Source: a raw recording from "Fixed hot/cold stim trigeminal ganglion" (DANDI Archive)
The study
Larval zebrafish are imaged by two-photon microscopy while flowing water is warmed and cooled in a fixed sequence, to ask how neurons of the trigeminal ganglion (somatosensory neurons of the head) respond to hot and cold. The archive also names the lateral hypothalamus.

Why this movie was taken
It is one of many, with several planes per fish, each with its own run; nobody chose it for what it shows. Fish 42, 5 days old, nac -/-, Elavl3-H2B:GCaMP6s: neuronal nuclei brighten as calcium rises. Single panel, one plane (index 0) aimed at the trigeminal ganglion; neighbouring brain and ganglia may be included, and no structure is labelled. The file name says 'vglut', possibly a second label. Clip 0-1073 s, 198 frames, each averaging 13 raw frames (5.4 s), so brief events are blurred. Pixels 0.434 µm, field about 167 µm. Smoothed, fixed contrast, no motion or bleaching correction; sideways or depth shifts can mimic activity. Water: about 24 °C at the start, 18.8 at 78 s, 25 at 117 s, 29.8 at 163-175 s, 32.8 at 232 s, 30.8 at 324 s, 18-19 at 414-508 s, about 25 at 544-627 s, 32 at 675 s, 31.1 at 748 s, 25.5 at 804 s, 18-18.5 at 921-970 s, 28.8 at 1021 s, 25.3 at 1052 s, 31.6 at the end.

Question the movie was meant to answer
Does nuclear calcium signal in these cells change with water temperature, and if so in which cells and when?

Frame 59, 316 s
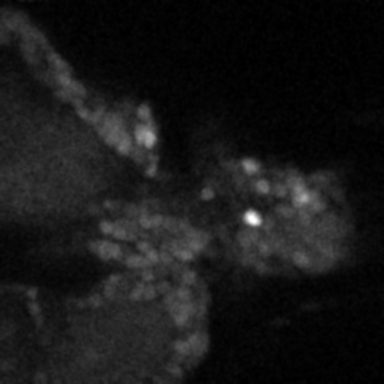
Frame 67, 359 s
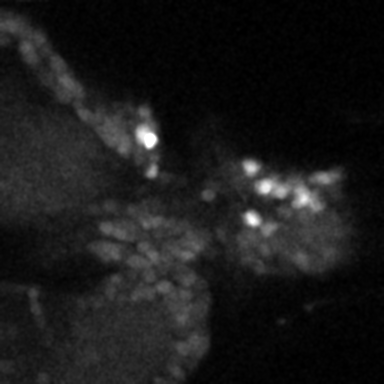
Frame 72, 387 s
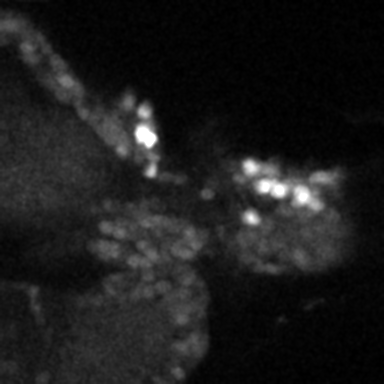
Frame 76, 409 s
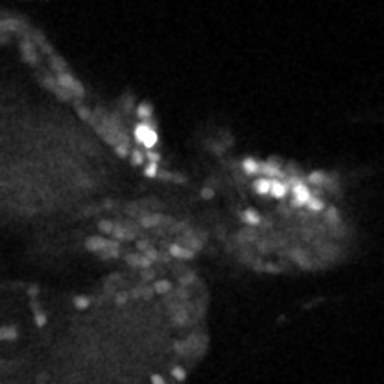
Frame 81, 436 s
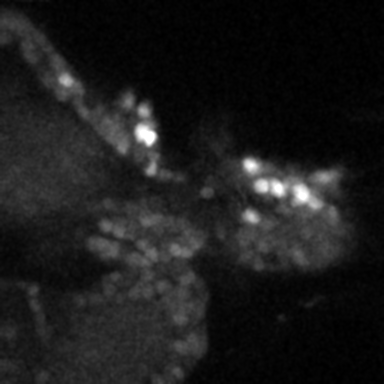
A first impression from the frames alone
The cell most sensitive to small drops in warm water ignores a larger drop later, while two lateral cells take over. Seen: the front-edge cell rises from about 260-305 s while water slips only 1-2 °C from 32.8 °C, and creeps up again from about 690 s as water slips from 32 to 31 °C. It stays near rest during the fall from 28.8 to 25.3 °C (1024-1057 s), when two lateral neurons light up strongly (1040 s). Inference: its gain may depend on how long or how far the skin was warmed beforehand, because the last warm phase was short and cooler. The lateral cells may adapt faster or respond in a different range, so a small cooling step would be coded by different cells according to history. Fatigue after the long cold plateau, or depth drift, is the main alternative.

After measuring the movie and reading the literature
Two cold-responsive ganglion cells outlast a third; cause unsettled
In one zebrafish larva, a head-ganglion cell that brightens when warm water starts to slip reacts only weakly to one later, cooler drop while two neighbours light up, but those neighbours had already risen over the same temperatures in both earlier coolings, and a single trial cannot show whether warming history, temperature range or a small focus shift is the cause.

The claim is that a front-edge ganglion cell, sensitive to slight cooling of warm water, later ignores a larger drop because of its thermal history. The test this needs, equal steps from equal temperatures after different holds, was not in the protocol, and the cross-movie check run here did not repeat the takeover.

Seen, in 1 cell: front-edge brightness climbs from 0.165 to 0.47 between 230 and 322 s, and from 0.205 to 0.31 between 680 and 745 s. In the 1 last dip it rises only from 0.155 to 0.23, then returns to 0.16: weak, not absent. Two neighbours brighten in that dip, but one starts during warming and the other rises again on rewarming, so they are not pure cooling reporters. Much of the first climb also occurs in flat 31.6-31.7 °C water.

The comparison was unequal. At 22-36 s after onset, the first slip and the last dip give +0.06 and +0.04. The fall from 748 s, at similar rate, gives +0.20, so a real difference remains.

Was the takeover special to the last dip? Across about 29 to 26 °C, the pair rose in 3 of 3 passages, and in fall 2 the front cell declined as they rose. No special memory of a short warm phase is therefore required for the pair. But the front cell rose in 2 of 3 passages, so a fixed temperature band does not explain it alone.

In the five other movies, 8 of 11 early-rising ROIs responded less to the last dip than to the slip at matched time, as the history idea predicts. Yet only 6 of 11 responded more to the second fall, and only 1 of 11 ROIs active in the last dip had risen in the same band before. Neither the history nor the band account is secured. Depth shifts with fast warming confound these planes; in the main movie the shift is milder and resting brightness barely follows it (r = 0.21), though resting brightness was 11% lower by the last dip.

Could processing produce it? Smoothing and 5.4 s averages blur timing and mix packed neighbours; the fixed contrast clips the brightest cells; a single plane can lose part of a nucleus. These could alter sizes and onset times, but are unlikely to create the pair's 0.3 to 0.8 rise. Cause and mechanism are untested.

Cold receptors' dependence on recent temperature is already modelled in mammalian endings (PMC4591370) and reviewed for TRPM8 (PMC7153793). What is left as new is the animal and setting, in a single trial; I rate it low.

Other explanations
Gain set by prior warming (the reader's inference, about 20%). For: the fall from 31.1 °C after about 75 s near 32 °C gave +0.20, the similar-rate dip from 28.8 °C +0.04; the short-warm dip at 175 s gave +0.03; 8 of 11 early ROIs elsewhere responded less to the last dip than to the slip. Against: starting temperature, the cold plateau and warm duration all changed together; only 6 of 11 responded more to fall 2 than to the last dip, near chance; the front cell was already partly active (0.31) before 748 s.

Depth shift (about 15%). For: planes move with temperature in the movies, an analogous cell leaves plane 2, and the front cell's resting brightness was 11% lower at 998-1022 s (0.168 to 0.149). Against: main-movie similarity at 1024-1050 s (0.84) matches 750-799 s (0.84-0.85), when the cell was bright; resting brightness barely followed plane similarity (r = 0.21, slope 0.13, n = 51 frames), about 0.01 over this range.

Rundown, bleaching or fatigue (about 10%). For: front-edge cold response 0.79 then 0.34; a neighbour fell to a third. Against: (186,299) peaked at 0.81 then 0.89.

Spontaneous or warming-related firing of the pair (about 10%). For: one rises during warming, the other on rewarming, and one had a transient at 712 s. One trial cannot exclude it.

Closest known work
Nearest, PMC4591370 (passages opened): model of cold-sensitive nerve endings in which TRPM8 desensitisation gives dynamic and static responses, silence on reheating and dependence on adapted state. Same: response to a drop depends on recent temperature. Differs: mammalian spikes and a model; no split between neighbouring cells.

PMC7153793 (passages opened): TRPM8 review; mice respond to cold relative to the surface they stood on, reduced without TRPM8 or with a PLC inhibitor. Same: adapted set point. Differs: mouse behaviour and channels.

PMC5492152 (passages opened): mouse cold fibres differ in threshold and in static versus dynamic response. Same: range fractionation. Differs: no warm-hold test.

PMC4197096 and PMC6618937 were not open; only their titles are seen, in reference lists. Left as new: only the setting, larval zebrafish head ganglion in vivo, and that in a single trial. Ten searches found no zebrafish report; I did not find or open the known larval trigeminal heat studies.

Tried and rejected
Saturation: compared values of the front cell and pair in slips and last dip are below 0.9; some cells reach 0.98-0.99 in the first cold phase. Sideways drift: registered, then peaks tracked within 3 px. Complete loss of the front cell from the main plane: not supported. Absolute and adaptation models: failed on the held-out dip. General band rule: tested in five movies and not repeated for the takeover, 1 of 11. The automatic detector did not give (186,299) its own ROI in the main movie, so its ROI counts can miss cells packed together; spacing between planes is unknown.

